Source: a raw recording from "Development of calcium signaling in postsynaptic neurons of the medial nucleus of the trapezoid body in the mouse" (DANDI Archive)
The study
The MNTB is an auditory brainstem relay of glycinergic neurons, each driven by a giant glutamatergic synapse, the calyx of Held. The authors image calcium in slices from mice aged one day to three weeks, spanning hearing onset at about day 12, while giving receptor agonists or trains of electrical stimuli.

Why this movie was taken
It is one of many recordings made to compare ages and receptors, and was not chosen for what it shows. A slice from a female mouse at postnatal day 21 receives AMPA, an agonist of AMPA-type glutamate receptors; dose and application time are not stored. Left: widefield GCaMP fluorescence (brighter as calcium rises), not corrected for bleaching. Right: dF/F against the first 40 s, smoothed, background not subtracted, roughly corrected for bleaching; black is -3.7%, dark grey no change, white +11%. On the right, paired light and dark edges suggest tissue movement, slowly darkening cells may be bleaching, and horizontal bands or uniform shifts may be optical. Motion is not corrected. There are 100 frames over 0-595 s, about 6 s apart (every second raw frame, pixels binned 4x4). Scale is not recorded; orientation may be rotated or mirrored.

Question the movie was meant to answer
Does fluorescence in MNTB cells at this age change during the AMPA recording, and if so when, where and by how much?

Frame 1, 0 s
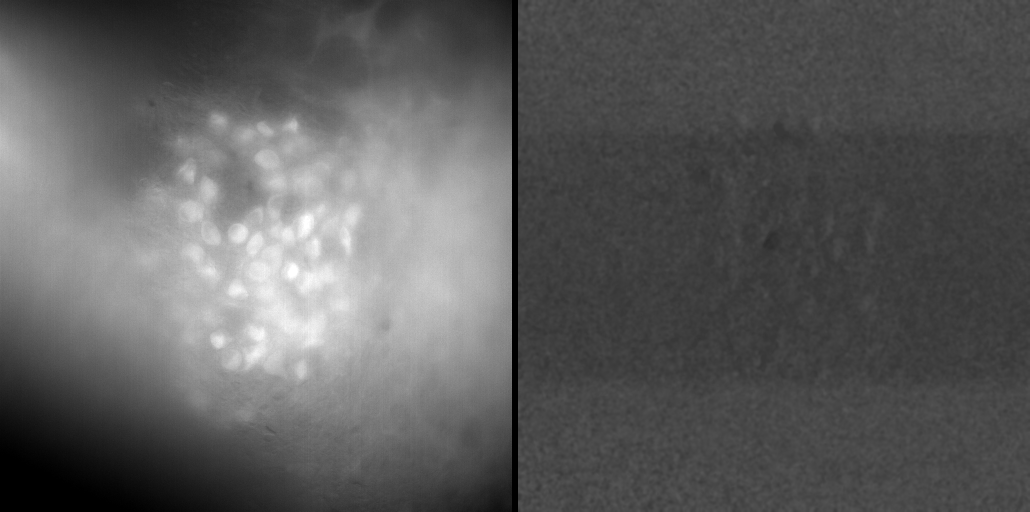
The MNTB sits here as a compact cluster of several dozen GCaMP-expressing cell bodies, rounded and tightly packed, within hazier tissue whose glow probably mixes out-of-focus neurons, neuropil and autofluorescence. The rounded somata fit MNTB principal neurons, glycinergic cells that each receive a calyx of Held. The calyx's glutamate opens AMPA receptors on the soma, and the cell relays each input as a precisely timed inhibitory output.

Bath AMPA bypasses the calyx and acts on the receptors directly. Calcium could rise through calcium-permeable AMPA receptors, through voltage-gated channels opened by depolarization, or through release from stores, while pumps and buffers oppose it. In other work, mature MNTB neurons have fast, GluA4-rich receptors and strong low-threshold potassium currents that limit firing, so at P21, well past hearing onset, the response may be small.

For now the population looks at rest: no group of somata stands out above baseline in dF/F. Differences in raw brightness reflect expression, depth and focus as well as resting calcium. One central soma lies slightly below its own 40 s average, which could mean a small calcium fluctuation or movement. The broad horizontal band crosses cells and background alike, so it is optical.

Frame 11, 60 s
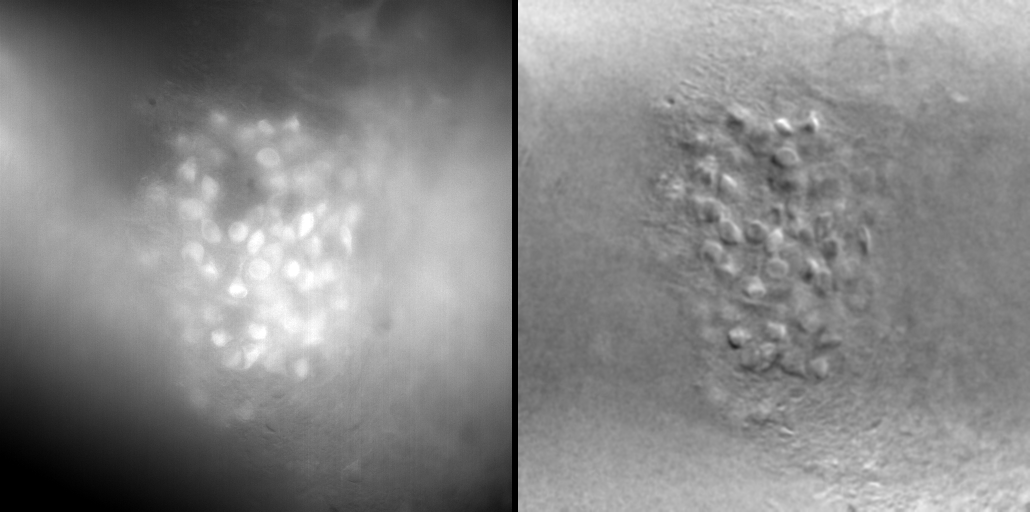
The slice stays quiet until about 42 s, then moves. That matters because movement can imitate a calcium response. By 48 s nearly every soma has paired light and dark edges, and by 60 s the relief is stronger and extends into the surrounding tissue, so the cells have shifted or changed focus. A solution change or AMPA-driven swelling, as ions and water enter depolarized cells, could do this, but the drug's arrival time is unknown.

At 60 s dF/F is also up by roughly 4% across tissue with no visible cells, and by more near two opposite margins. Neuropil calcium might contribute, but such a broad, banded rise looks largely optical. A few somata have bright bodies or rims above this background, possibly cytoplasmic calcium or just refocusing, so a response is not yet established.

Correcting the first note, the dim central soma was not briefly fluctuating: it and one near the cluster's edge crept up slightly through 42 s, before the movement, perhaps from slow calcium or focus drift.

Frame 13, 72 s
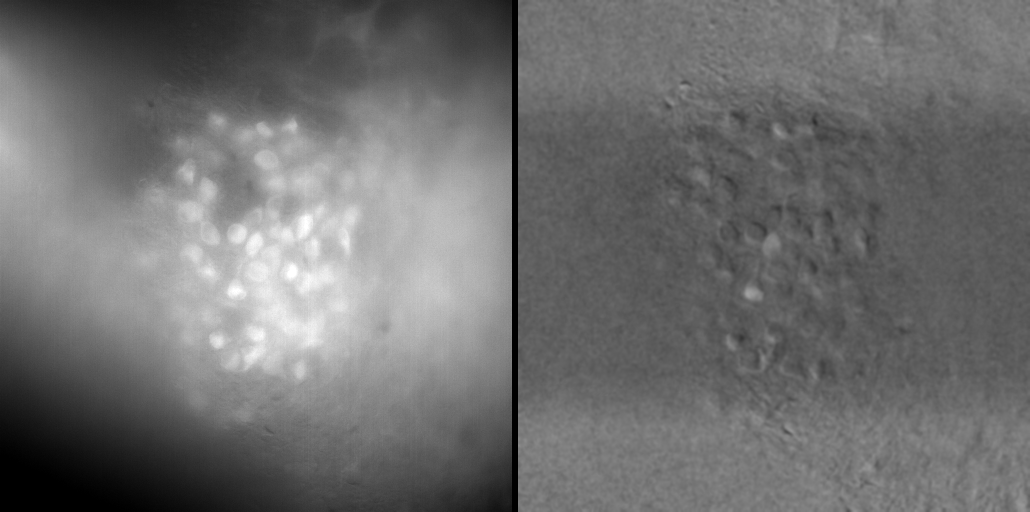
The slice has largely settled back, and the cells show no shared calcium rise. The edge relief fades sharply by 66 s as the somata swing past their baseline positions and then drift back close to them, so a brief mechanical or focus disturbance now seems likelier than sustained AMPA-driven swelling. The tissue-wide brightening also falls, to roughly 1.6% across the middle of the slice, and it falls in cell-free tissue too, which supports an optical origin.

Two neighbouring somata in the middle of the cluster stand out as the relief clears. At 72 s they are filled almost evenly, one about 3% above its surroundings and the other about 2%, without strong paired edges. They are the best candidates so far for raised somatic calcium, although a residual focus change could also brighten whole cells.

Most other somata keep only faint rims or dark crescents. If AMPA has arrived, these neurons may be limiting calcium entry or clearing it quickly. Equally, the drug may not have reached them, and the two cells may be spontaneously active.

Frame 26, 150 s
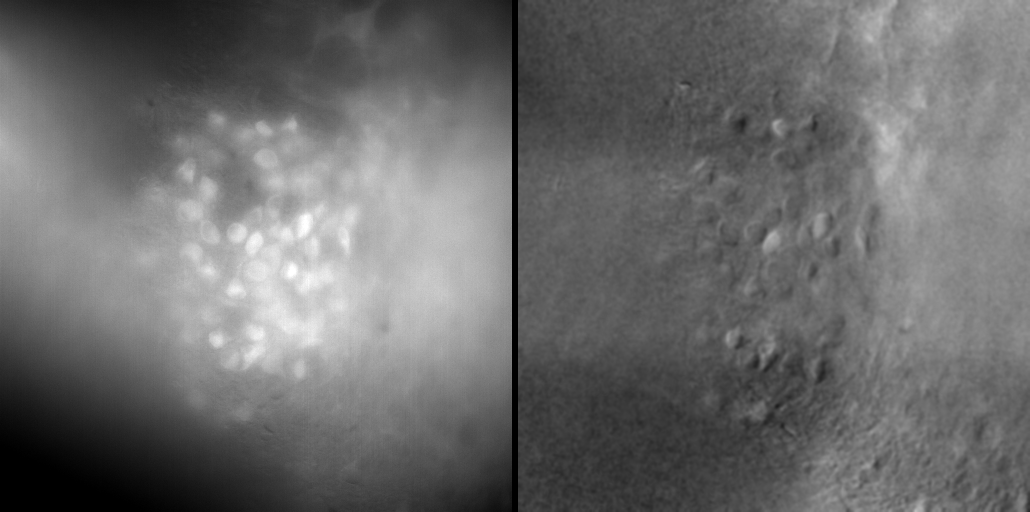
A calcium signal may be starting beside the MNTB rather than in its principal neurons. Between 138 and 150 s, tissue along one flank rises from near baseline to roughly 5%, with brighter, streaky patches against the nucleus. This rise stops unevenly at the cluster's edge, so a uniform lamp change or horizontal band cannot fully explain it. Arriving AMPA could be depolarizing neighbouring neurons and their processes or, less directly, raising glial calcium; swelling or a focus shift could also contribute. The horizontal bands change at the same time, so part of the rise is optical.

Most MNTB somata do not join in. Of the two earlier candidates, the brighter one fades by about 108 s, as a transient or refocusing would, while the other stays raised. A soma near the cluster margin also stays bright, and another near the flank stands out more by 150 s. Dark edges beside several cells suggest residual displacement, so a population-wide somatic response remains unproven.

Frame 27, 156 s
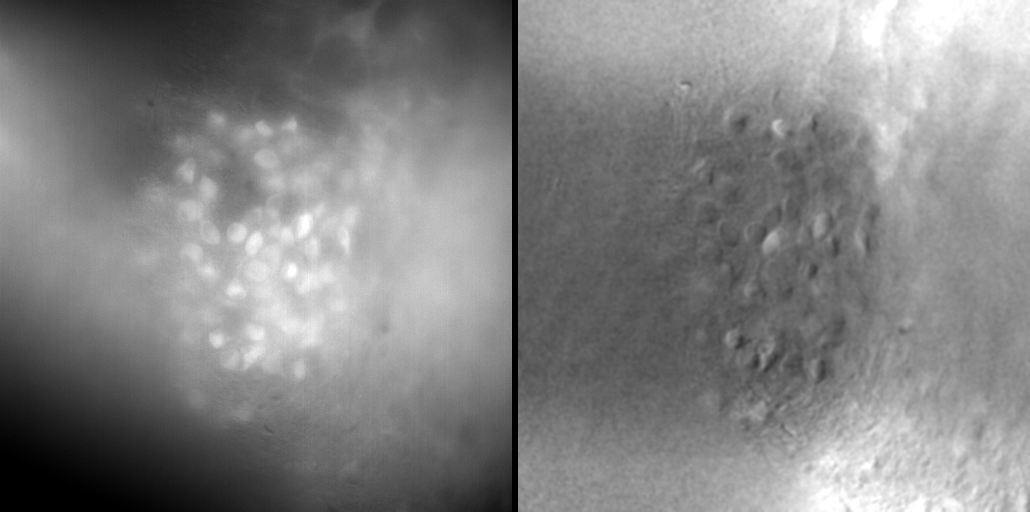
The MNTB neurons still show no shared calcium rise, while the signal in the tissue along one flank persists. Most of what changes in these 6 s is optical: two opposite margins jump by about 5%, nearly cell-free tissue included, while the band across the nucleus stays level to within about 0.2%. The somata only look darker against the brightened margins, so there is no sign of calcium being cleared from them.

Comparing tissue within the same band largely sidesteps the optical change. Beside the nucleus, the flank holds at about 4.5%, and nearer 6% in its streaky part, while tissue on the opposite side holds near 1.7%, so the difference between them is kept. At the brightened margin, the flank side also exceeds the far side by about 4%, with a patchy texture. This is consistent with calcium rising in neuropil, neighbouring neurons or glia, perhaps as AMPA arrives, but swelling or uneven illumination could contribute.

The few raised somata keep nearly the same contrast with their neighbours, and the dark crescents persist, pointing to steady calcium differences or a lasting displacement rather than a new response.

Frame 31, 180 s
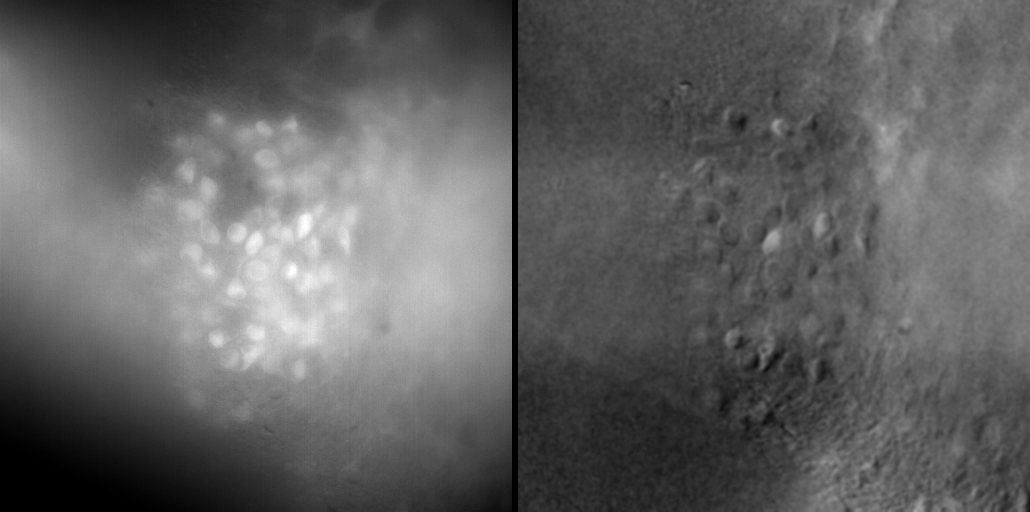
The MNTB neurons still give no shared calcium response, and the raised signal beside them is weakening rather than building. From 156 to 174 s the flank tissue next to the nucleus eases from about 4.6% to 3.6%, while the opposite side slips from about 1.7% to 1.1%. The extra loss on the flank could be calcium slowly being cleared from neuropil or glia, but most of the decline is shared across the slice and so may be bleaching, light or refocusing.

By 180 s both outer margins lose about 5%, with or without visible cells, while the middle hardly changes. This abrupt, banded shift is optical, so the darker somata at the cluster's ends have not lost calcium. The flank side still exceeds the far side by about 2% within the middle band, so a regional difference survives, without proving an AMPA effect.

Two central somata stay evenly raised, by roughly 2 and 3.5% above their neighbours. Such steadiness suggests maintained calcium or a lasting focus offset more than fresh spiking. Dark crescents elsewhere also persist, indicating that some displacement remains.

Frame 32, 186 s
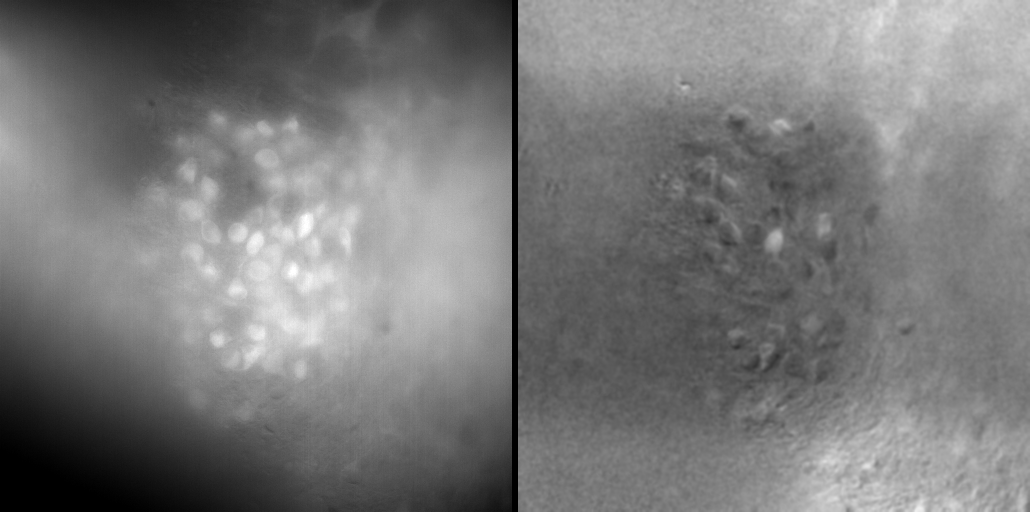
The MNTB neurons still show no shared calcium rise. Instead, the slice shifts slightly again: the crescents around many somata change direction within 6 s, and fine relief appears in the tissue between cells. The soma at the cluster's end turns from a bright crescent into a bent rim, so its brightness owes much to displacement.

One central soma keeps its evenly filled shape, roughly 4% above its surroundings, even as its neighbours' edges rearrange. That makes maintained cytoplasmic calcium more plausible there, though a lasting focus offset could do the same. Its raised partner looks patchier, but allowing for the shift it keeps its contrast of about 2%, so this is a displaced cell rather than one losing calcium.

Both outer margins jump by about 5%, cell-free tissue included, so this is optical again. Within the middle band, both the flank and the opposite side gain a few tenths of a percent, and the flank stays about 2% higher. The regional excess therefore persists through the shift, whether it reflects calcium in neuropil or glia, or uneven light.

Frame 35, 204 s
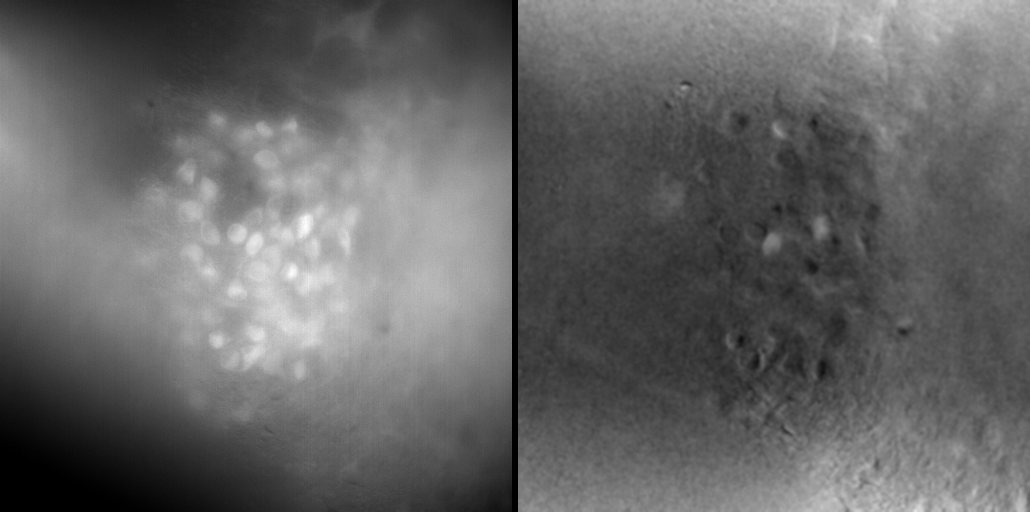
The MNTB neurons still show no shared calcium rise; the activity that holds up best is confined to a few cells. Two central somata stay filled while edges rearrange around them, each about 3-3.5% above its surroundings at 204 s, but they are moving in opposite directions. The first has eased from about 4% at 186 s, while its partner nearer the flank has climbed from about 2%. A common focus change would not easily brighten one and dim the other, so sustained but independently varying cytoplasmic calcium fits both, though local refocusing still could.

At the cluster's edge opposite the flank, a soft round patch emerges from 192 s, peaks at about 198 s, roughly 1% above nearby tissue, and is still visible at 204 s. It could be an out-of-focus neuron gaining calcium, but relief there at 186 s makes refocusing just as plausible.

Between 198 and 204 s the middle of the slice dims by about 1.5%, cell-free tissue included, so this is mostly optical, not calcium clearance. The flank keeps only a slight excess over the far side. Dark crescents and spots on other somata fit continuing movement.

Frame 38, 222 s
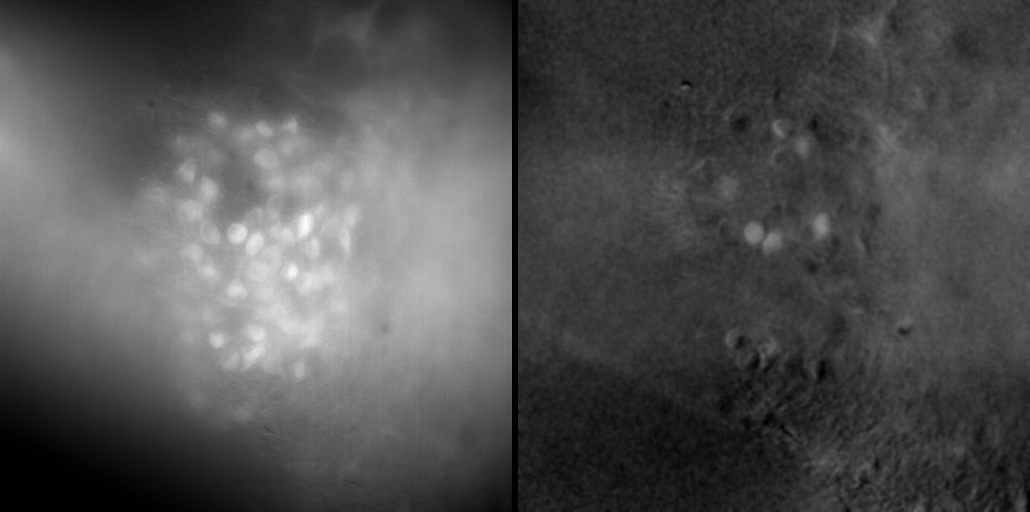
Individual MNTB neurons now appear to be gaining calcium one at a time. A soma touching one of the central pair is level with its surroundings at 204 s, shows as a faint disc at 210 s and climbs to about 3-3.5% above them by 222 s, brightening in the raw fluorescence too. It fills evenly while crescents on nearby cells barely change and the slice is nearly still, making this the strongest evidence yet for a somatic calcium rise rather than movement. Two softer somata further along the cluster also emerge by 216-222 s, at about 1.5-2.5%.

A climb over 12-18 s suggests sustained calcium entry outpacing clearance, rather than a single brief spike. AMPA reaching cells at different depths could produce this staggered recruitment, but spontaneous activity or failing calcium control in a stressed cell remains possible.

The central pair stays raised, the member nearer the flank still creeping up and the other still easing, and most somata do not join. The patch at the cluster's edge breaks up, so refocusing now seems likelier there. The outer margins' swings remain optical.

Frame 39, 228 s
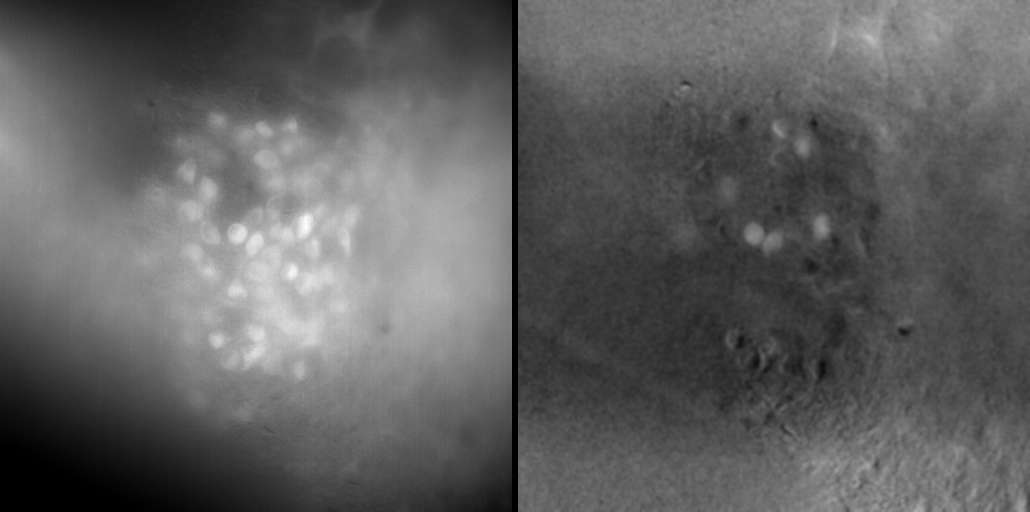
The MNTB soma that has been climbing now levels off, gaining only a few tenths of a percent in 6 s. It stays evenly filled, about 3.5-4% above its surroundings, as expected if calcium entry and clearance are coming roughly into balance, though 6 s is too short to prove a plateau. Because out-of-focus glow is not subtracted, its true GCaMP change is probably larger. The central pair stays raised, its member touching this soma perhaps slightly weaker. Of the two softer somata, one strengthens to about 3% and the other holds near 1.5%. Other neurons do not join, so activation remains sparse.

A soft round patch about 1% above nearby tissue has emerged near the edge opposite the flank. It lies a few cell widths from the patch seen at 204 s, which has faded, so this is a second site rather than the same one returning. A deep neuron gaining calcium fits, but so does refocusing.

Both outer margins jump by about 4%, cell-free tissue included, while the middle hardly changes, so this largest change is optical. Crescents at the cluster's end barely move.

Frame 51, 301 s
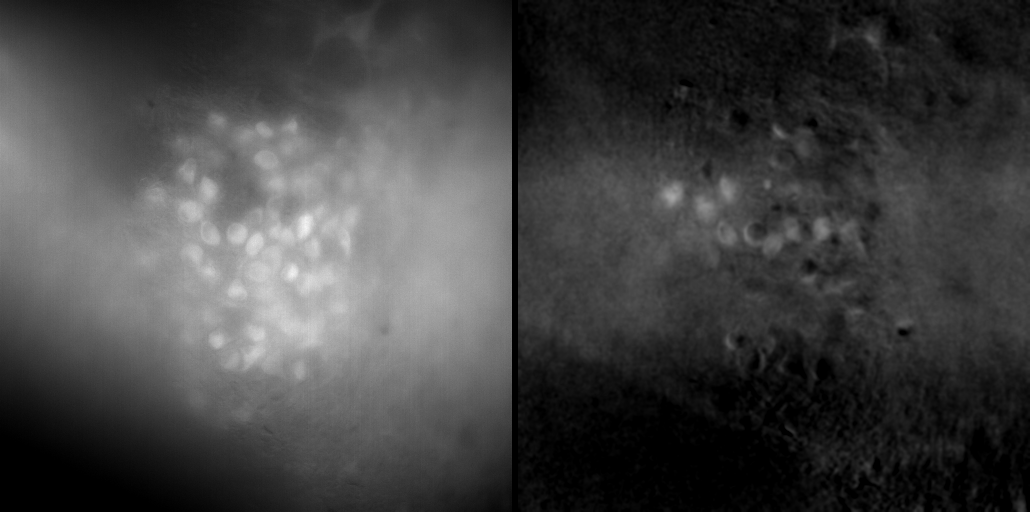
Individual MNTB neurons are raising and lowering calcium in turn, and the activity is shifting toward the cluster edge opposite the flank. The soma that peaked at 228 s weakens through 240-252 s and is only a rim by 264 s, dimming in raw fluorescence too. The balance of entry and clearance I proposed at 228 s was therefore just the top of a transient, about 25 s wide at half height.

As it fades, a soma nearer that edge appears at 252 s, reaches about 4.5% above its surroundings by 264-276 s, then weakens. By 301 s a cell at the very edge is equally bright, having been faint at 288 s, and a neighbour has strengthened. Another soma beside the central pair rises by 252 s, peaks near 264 s and slips by about a third, and a weaker one on its flank side follows from about 264 s.

This staggered recovery suggests that pumps and buffers still clear calcium; in other work the plasma-membrane calcium pump PMCA2 is present in these somata (PMC5304411). AMPA reaching cells unevenly, local excitation or spontaneous activity could each explain the sequence, and most neurons remain uninvolved. The deep drop at both margins by 301 s is optical.

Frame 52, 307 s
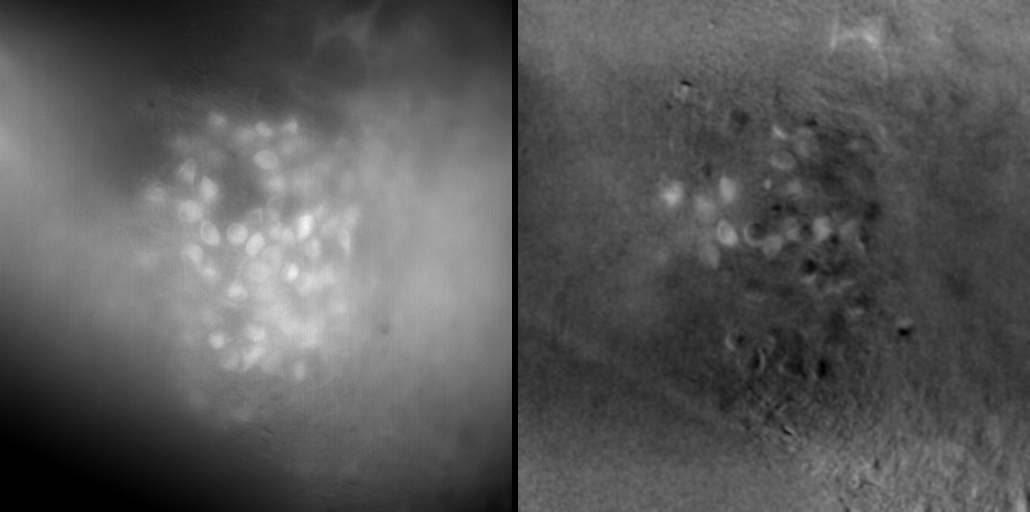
Calcium activity among the MNTB neurons keeps changing hands cell by cell near the edge opposite the flank. A soma just inside the bright edge group, mostly a rim at 301 s, is fuller at 307 s, roughly 3.5% above its surroundings, and a softer neighbour beside it also stands out more. Meanwhile one of the edge group's inner members has faded to about half its earlier contrast, while the outermost cell and the third member stay bright. Crescents elsewhere hardly move, so opposite changes in adjacent cells fit calcium rising in some neurons and being cleared from others better than a slice-wide shift, though local refocusing remains possible after only 6 s.

This neighbourhood could share AMPA exposure or excitatory input, or simply contain less stable cells. The central pair persists, and most neurons still do not join. Both outer margins jump by about 5%, cell-free tissue included, while the middle hardly changes, so the largest change is optical.

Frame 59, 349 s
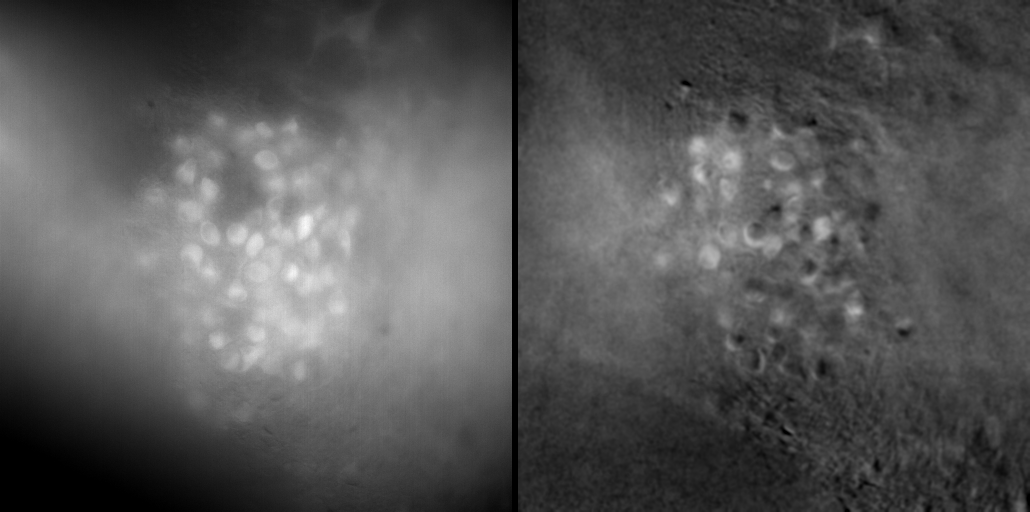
Calcium activity is spreading to more MNTB neurons while still passing from cell to cell. The central soma nearer the flank, raised steadily since about 200 s, flares to about 5% above its surroundings at 319-325 s, the strongest somatic rise so far, and then eases. A soma across the cluster from the edge group fills to about 4% at 319 s and has lost more than half of that by 349 s. At one corner, two neighbouring somata that were near background at 325 s are brighter by 337 s, and a third fills in by 349 s, reaching about 2-5%. Meanwhile the soma just inside the edge group fades after 325 s and the outermost cell loses about 40% of its contrast.

Recruitment also reaches the flank side, where a soma brightens to about 4.5% at 343-349 s, so a single unstable neighbourhood no longer explains everything. Prolonged AMPA receptor drive fits, with each cell crossing its own threshold and later clearing calcium, but spontaneous activity remains possible.

Tissue across the nucleus and outside the corner and edge group gains about 2%, against 1% beside the flank. As it brightens with the recruited somata, neuropil or deeper neurons may contribute, alongside uneven light. The margins' drop at 349 s is optical, and many somata remain uninvolved.

